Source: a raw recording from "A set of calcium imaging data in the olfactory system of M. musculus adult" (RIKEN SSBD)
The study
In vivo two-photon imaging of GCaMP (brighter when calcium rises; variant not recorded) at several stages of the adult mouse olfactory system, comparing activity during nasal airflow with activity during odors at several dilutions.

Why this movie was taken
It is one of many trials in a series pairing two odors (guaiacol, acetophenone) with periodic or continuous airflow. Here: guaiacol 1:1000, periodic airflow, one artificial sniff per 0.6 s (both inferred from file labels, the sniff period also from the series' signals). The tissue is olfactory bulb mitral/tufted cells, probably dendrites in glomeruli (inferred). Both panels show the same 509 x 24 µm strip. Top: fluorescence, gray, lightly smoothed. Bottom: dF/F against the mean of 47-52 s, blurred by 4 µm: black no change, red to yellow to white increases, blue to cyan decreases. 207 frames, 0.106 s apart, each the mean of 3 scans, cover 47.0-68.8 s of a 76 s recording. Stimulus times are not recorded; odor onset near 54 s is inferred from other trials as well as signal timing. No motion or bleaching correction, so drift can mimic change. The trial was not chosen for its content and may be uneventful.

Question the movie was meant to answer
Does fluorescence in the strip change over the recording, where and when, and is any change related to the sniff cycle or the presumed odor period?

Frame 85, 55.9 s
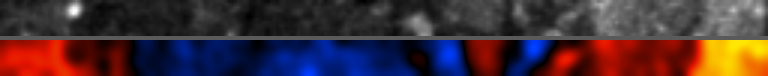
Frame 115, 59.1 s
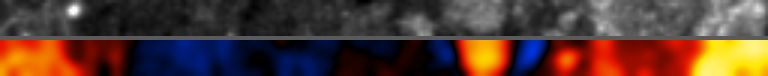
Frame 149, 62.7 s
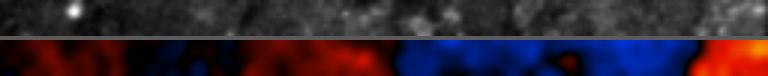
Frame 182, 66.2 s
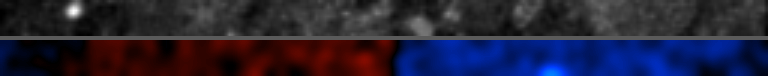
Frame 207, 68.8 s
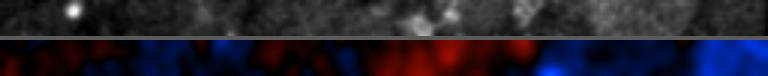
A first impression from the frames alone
After guaiacol the strip splits into raised and lowered territories that do not follow how strongly each region was driven. Seen: from about 61.3 to 66.2 s calcium is mostly raised from beside the bright spot through the middle. It is lowered almost without interruption from the middle's far edge to the border of the far end. The lowered territory includes strongly driven regions (patch, bright neuropil) and tissue that was weakly driven or suppressed (flanking zones, the edge next to the middle). The tissue beyond the bright spot was strongly driven for about 6 s yet returns to about baseline with no comparable undershoot. Inference: intrinsic after-hyperpolarization or calcium-activated potassium current in each driven tuft would predict undershoot in proportion to drive, so it is not enough. A network signal spanning several glomeruli (short-axon or periglomerular cells), shared modulation of sensory release, or a local blood-flow or depth change could set such territories.

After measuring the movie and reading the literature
After-odor rise and dip differ by glomerulus
In all three guaiacol trials of one imaging field, one patch of a mouse's olfactory bulb became more active for several seconds after the odor stopped while other patches became less active; the changes are a patchwork rather than two clean territories, and part of the apparent split comes from looking at one moment of each sniff.

The tests that would settle the cause were not possible: no blank trial, no calcium-insensitive label, no sensory-terminal recording, no pharmacology. Everything below comes from six trials of one field.

After guaiacol ends, activity does not return evenly to baseline. Averaged over whole sniff cycles, the middle stretch is raised by 13-17% in 3 of 3 trials, and the patch, the tissue at 364-384 µm and the bright neuropil are lowered by 3-11% in 3 of 3. Signs hold in the gray panel and with a later baseline, and lateral shift is small. Frame averaging and blurring cannot make changes of this width.

Two continuous territories is too simple. The still frames were sampled near the trough of the sniff for much of the strip. The edge beside the middle and the zone at 291-302 µm look about as blue in the sampled pre-odor frames; over all phases each is clearly lowered in only 1 of 3 trials. The stretch at 95-155 µm looks red in those frames but is not raised in 3 of 3. Time courses differ within the lowered part, and the main borders sit on tissue edges that also bound odor responses. The raised zone beside the spot was already raised during the odor and is probably a tail.

The claim that aftereffect does not simply follow drive holds for guaiacol. Tissue beyond the spot was driven as strongly as the patch, yet it failed to undershoot in 3 of 3 trials while the patch did in 3 of 3. This counts against drive-proportional hyperpolarization alone. It does not exclude it as one component: in continuous-flow acetophenone, post-odor signal falls with early peak (rho -0.91), but this is clear in only 1 of 6 trials, and some acetophenone regions were already suppressed during the odor.

My reading (inference, about 60%) is a superposition of separate glomerulus-specific effects: depression after activity or adaptation, an OFF rise in the middle after guaiacol, and a sniff-locked tail under periodic flow. Sensory adaptation, local inhibition and its release are untested. A single multi-glomerular signal is not needed.

The probable source paper could not be read. The nearest paper opened, PMC13066794, already reports inverted, odor-specific post-odor responses in mitral/tufted glomerular dendrites. What remains is the airflow comparison: after acetophenone the middle is +28% in 2 of 2 periodic trials and -25% in the one continuous trial. Residual odor is the simple explanation to exclude first. An idea that the middle trades sniff-locking for a tonic rise was withdrawn, because locking had already fallen during the odor.

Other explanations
1. Sniff-phase aliasing of the still frames: shown for the continuity of the split; does not produce the cycle-averaged changes or their presence under continuous flow.

2. Drive-proportional intrinsic after-hyperpolarization alone: about 10%. Against: tissue beyond the spot, driven as strongly as the patch, has no undershoot in 3 of 3 guaiacol trials while the patch does in 3 of 3; 342-357 µm, strongly driven late in acetophenone (about +93 to +95% in the two periodic trials), is only about -5% after the periodic trials and +10.6% after the continuous one. For, as one component: rho -0.91 in trial 98.

3. One network signal spanning a contiguous territory: about 10%. Against: near-zero zones inside it, different time courses, borders on tissue edges. Local inhibition or its release as one cause remains open.

4. Receptor-cell adaptation or odor-specific sensory inhibition and its release: not separable here; about as likely as postsynaptic causes (inference).

5. Motion, depth change, blood flow, bleaching: below 10% for the main pattern. Lateral shifts are small and opposite signs meet at fixed borders by odor and flow. Depth and vessel changes were not measurable, because no calcium-insensitive label exists; they remain possible for small spots such as the 365 µm bottom-edge object.

6. Slow shared drift: changing the baseline to 51.8-54.2 s changes region means by less than about 2% in the guaiacol trials.

7. Projection or averaging: each frame averages 3 scans and the color panel is blurred by 4 µm, which could soften borders and mix neighbors over a few µm but not create changes across 24-86 µm regions. The undivided detector offset shrinks dF/F in dim tissue but does not flip its sign; the gray panel gives the same signs, with display-scaled sizes that should not be read as dF/F.

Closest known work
Nearest, opened: PMC13066794 (passages), iScience 2026. Same: post-odor responses in mitral/tufted glomerular dendrites of mice, acetophenone among the odors; ON-responding glomeruli suppressed and suppressed ones activated after offset; ON and OFF vectors anticorrelated; release of local inhibition suggested, mechanism left open. Left as new here: comparison of periodic and continuous airflow in the same field, and the lack of a simple relation to drive across regions in one field.

PMC3578271 (opened, passages): OFF responses in juxtaglomerular neurons; odor-inhibited glomerular neuropil. No multi-glomerulus aftereffect map in the passages read.

PMC8059884 (opened, passages): suppressive mitral/tufted calcium responses were nearly always accompanied by reduced glutamate; some increases return slowly after offset. Bears on rival 4.

PMC13116878 (opened, passages): stable glomerulus-specific baseline activity driven partly by airflow.

PMC4585128 (search listing only): habituation to prolonged odor reflecting reduced peripheral input.

Patterson, Lagier and Carleton 2013 PNAS, odor afterimage (seen only as a citation; not opened).

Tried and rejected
Two contiguous territories: rejected. A border as evidence of a network territory: not supported, the edges near 260 and 460 µm look like tissue edges and also bound odor maps. ON-OFF anticorrelation as a rule for this field: column r is negative in 4 of 6 trials (-0.36, -0.30, -0.61, -0.31) and positive in 2 of 6 (periodic acetophenone, +0.50 and +0.52), where sniff-locked signals persist. Undershoot scaling with early peak as a general rule: clear in 1 of 6 trials; several drive measures were tried and regions are not independent. Tonic rise replacing sniff-locking in the middle: withdrawn, the loss begins during the odor. Lateral motion: rejected. Detector offset hiding an undershoot beyond the spot: unlikely, since that tissue falls 15-21% below baseline after acetophenone in 3 of 3 trials, though it was already slightly below baseline during that odor. The bright spot was not used as a calcium-insensitive reference.

